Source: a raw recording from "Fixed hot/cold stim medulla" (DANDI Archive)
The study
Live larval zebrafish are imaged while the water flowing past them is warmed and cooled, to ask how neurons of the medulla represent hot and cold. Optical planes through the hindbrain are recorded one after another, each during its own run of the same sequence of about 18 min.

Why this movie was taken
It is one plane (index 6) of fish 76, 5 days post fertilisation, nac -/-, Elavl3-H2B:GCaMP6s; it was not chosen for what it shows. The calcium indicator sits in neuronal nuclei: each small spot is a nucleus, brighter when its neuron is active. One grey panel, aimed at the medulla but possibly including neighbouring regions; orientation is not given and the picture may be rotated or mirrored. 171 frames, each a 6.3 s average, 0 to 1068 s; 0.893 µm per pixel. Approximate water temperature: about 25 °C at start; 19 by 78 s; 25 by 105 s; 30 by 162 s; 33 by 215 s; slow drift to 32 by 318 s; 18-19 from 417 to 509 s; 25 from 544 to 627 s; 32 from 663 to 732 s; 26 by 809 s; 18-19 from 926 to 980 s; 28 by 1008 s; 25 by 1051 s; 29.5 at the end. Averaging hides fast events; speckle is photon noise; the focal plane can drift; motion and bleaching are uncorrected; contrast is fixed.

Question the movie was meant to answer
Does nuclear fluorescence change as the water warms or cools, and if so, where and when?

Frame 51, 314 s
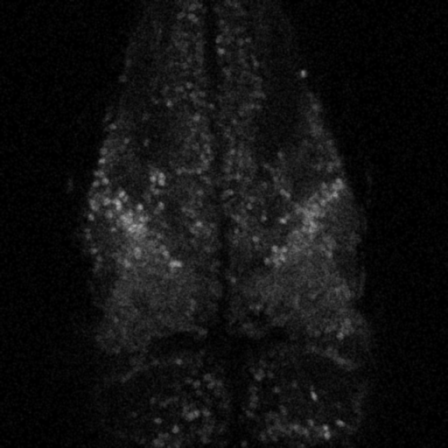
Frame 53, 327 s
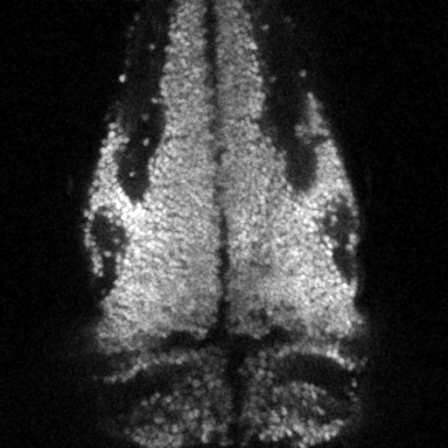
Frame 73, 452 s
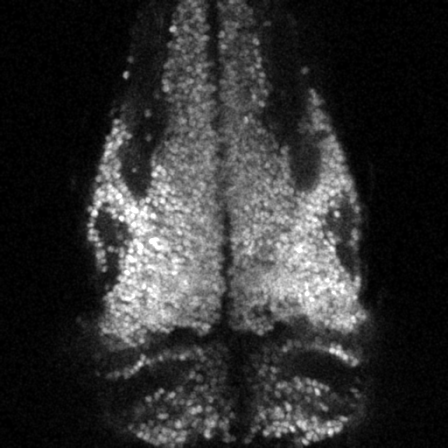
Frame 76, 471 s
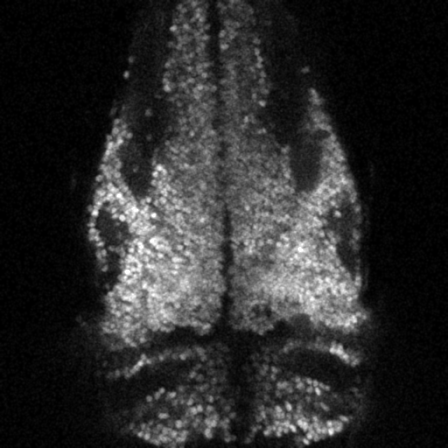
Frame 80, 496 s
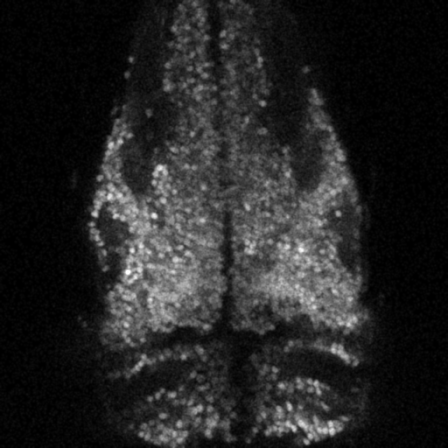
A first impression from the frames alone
Two reversible surges of nuclear calcium flood the hindbrain and tectum in warm water, without a matching thermal step. Frames: at 314 s and 691 s only scattered nuclei are bright; by 327 s and 697-704 s almost every hindbrain nucleus is bright, while neuropil stays dark. Both surges recover and then recur, so this is not simple cell death. The water was near 32 °C both times, and the second surge came sooner after the warm plateau began (about 34 s against about 100 s). Inference: heat-promoted seizure or spreading depolarisation, perhaps primed by the first event. Hypoxia in warm water or laser load are alternatives that the background does not exclude. The study description mentions no such events, and they would dominate any temperature regression run on this plane.

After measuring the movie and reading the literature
Repeated brain-wide calcium floods in warm water
In one of three young zebrafish, in two of the four brain planes examined, almost every imaged hindbrain nucleus brightened within seconds in warm water (four surges in all) and later recovered, but whether warmth caused the surges was not tested.

The tests that would settle cause and mechanism cannot be run here: there is no recording at constant 25 °C with equal laser time, and no field potential, heartbeat or oxygen measurement. What follows separates what is seen from what is inferred.

Seen: in plane 6 of fish 76 mean brain brightness jumps from 0.17 to 0.91 (314-327 s) and from 0.18 to 0.82 (691-704 s), and recovers both times. Of 544 nuclei, 99.6% and 96.5% more than double, and bins not chosen by the surge agree. Plane 9 surges twice as well. In total there are four surges in 2 of 6 movies and 1 of 3 fish; planes 1 and 4 of the same fish and two other fish show at most 11% of bins doubling in the same warm windows. All four surges began at about 31.5-33.2 °C, so warmth accompanies them but is not sufficient. Plane 6's first surge also began within a frame of the start of cooling.

Could processing have made this? Background and skin stay constant, soma and neuropil rise unequally, and nothing shifts at onset. Averaging to 6.3 s hides the true speed and any rapid discharge, and makes sub-frame timing approximate, but cannot create a surge lasting minutes. The excerpt shows one plane at a time, so a front moving in depth would be missed. The fixed contrast clips at most about 0.6% of pixels.

My reading is mass depolarisation of the spreading kind, about 55%. Its best support is a single surge, plane 9's second, where a front crosses both sides in about 8 s at 30-39 µm/s, with r2 0.63 against at most 0.024 when shuffled. Plane 9's first surge has a weaker lateral-to-medial order. Plane 6's two surges cross in 2.5-3.5 s with little order, which counts against a classic wave. The plateau's quietness is photon noise and supports nothing. Gradual recruitment before surge 1 and plane 9's dip and second rise suit a seizure (about 30%). Hypoxia or laser load may underlie either.

Time above 30 °C before onset was 118, 41, 19 and 14 s, but the last two are not distinguishable, plane order is inferred, and priming cannot be told from decline.

The record mentions none of this. The nearest paper opened is PMC12540463, spreading depolarisation in isolated zebrafish tectum; heat-linked cases exist in mutant mice. A 2022 PNAS paper on warming larvae could not be opened. What is left as new is recurrence near 32 °C without drugs, in one fish. Such planes would dominate a temperature regression and should be screened out.

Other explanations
1. Generalised seizure without mass depolarisation: about 30%. For: gradual recruitment, fast spread in plane 6, dip and second rise in plane 9. Against: minutes-long plateaus, where drug-induced larval events come one to two a minute; but nuclear GCaMP6s decays slowly, and no large movement shows at onset in 6.3 s averages. Untested without field potential.
2. Calcium or indicator change without depolarisation (temperature, pH, store release): about 10%. A cold-linked brightening is real, but it is far smaller and of opposite sign to the warm onset.
3. Gain, laser, focus, splice or averaging artefact: under 3%.
4. Ordinary warmth coding: under 2%; heat-active cells in plane 4 are a sparse bilateral set.
UPSTREAM CAUSE, separate from 1 and 2: hypoxia, poor circulation or accumulated laser load, about 60% as a contributor. For: 2 of 4 planes of this fish (both higher index), 0 of 2 other fish at similar heat. Against: recovery each time. Untested. Cooling onset as the trigger of plane 6's first surge fits 1 of 4 surges only.

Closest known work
NEAREST OPENED: PMC12540463: potassium-induced spreading depolarisation in isolated zebrafish tectum, citing Terai 2021 in vivo adult tectum. Same class of event if my reading is right; differs in trigger, region and age, and it did not examine propagation.
PMC10445687 (opened): a hyperthermic seizure raised spreading-depolarisation frequency over 4-fold in Scn1a-deficient mice; none in wild type. Differs in species, genotype and timescale.
PMC6424556 (opened): PTZ seizures in larvae recruit all regions, one to two per min. Differs: drug, short events.
PMC5579280 (opened): locust chill coma begins with spreading depolarisation; cold, not warm.
PMC8044138 (opened): mouse seizures culminating in spreading depression.
PMC11214424 (opened): only cites Andreassen et al. 2022 PNAS, 'Brain dysfunction during warming is linked to oxygen limitation in larval zebrafish'. That paper was not found or opened and may be the closest; its details are memory only.
PMC13607438 not opened.
LEFT AS NEW: repeated reversible surges at about 32 °C without drug, within one run, in one fish; unless the PNAS paper covers it.

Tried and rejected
Gain, laser step, saturation, motion, splice. Quiet plateau as evidence for depolarisation block: withdrawn, photon noise explains it. One wave speed for all surges: rejected, only 1 of 4 has a strong front. Durations as biology: confounded by cooling. Heat as sufficient cause: rejected by 4 of 6 movies. Swelling from brain outline: width follows brightness, unusable.

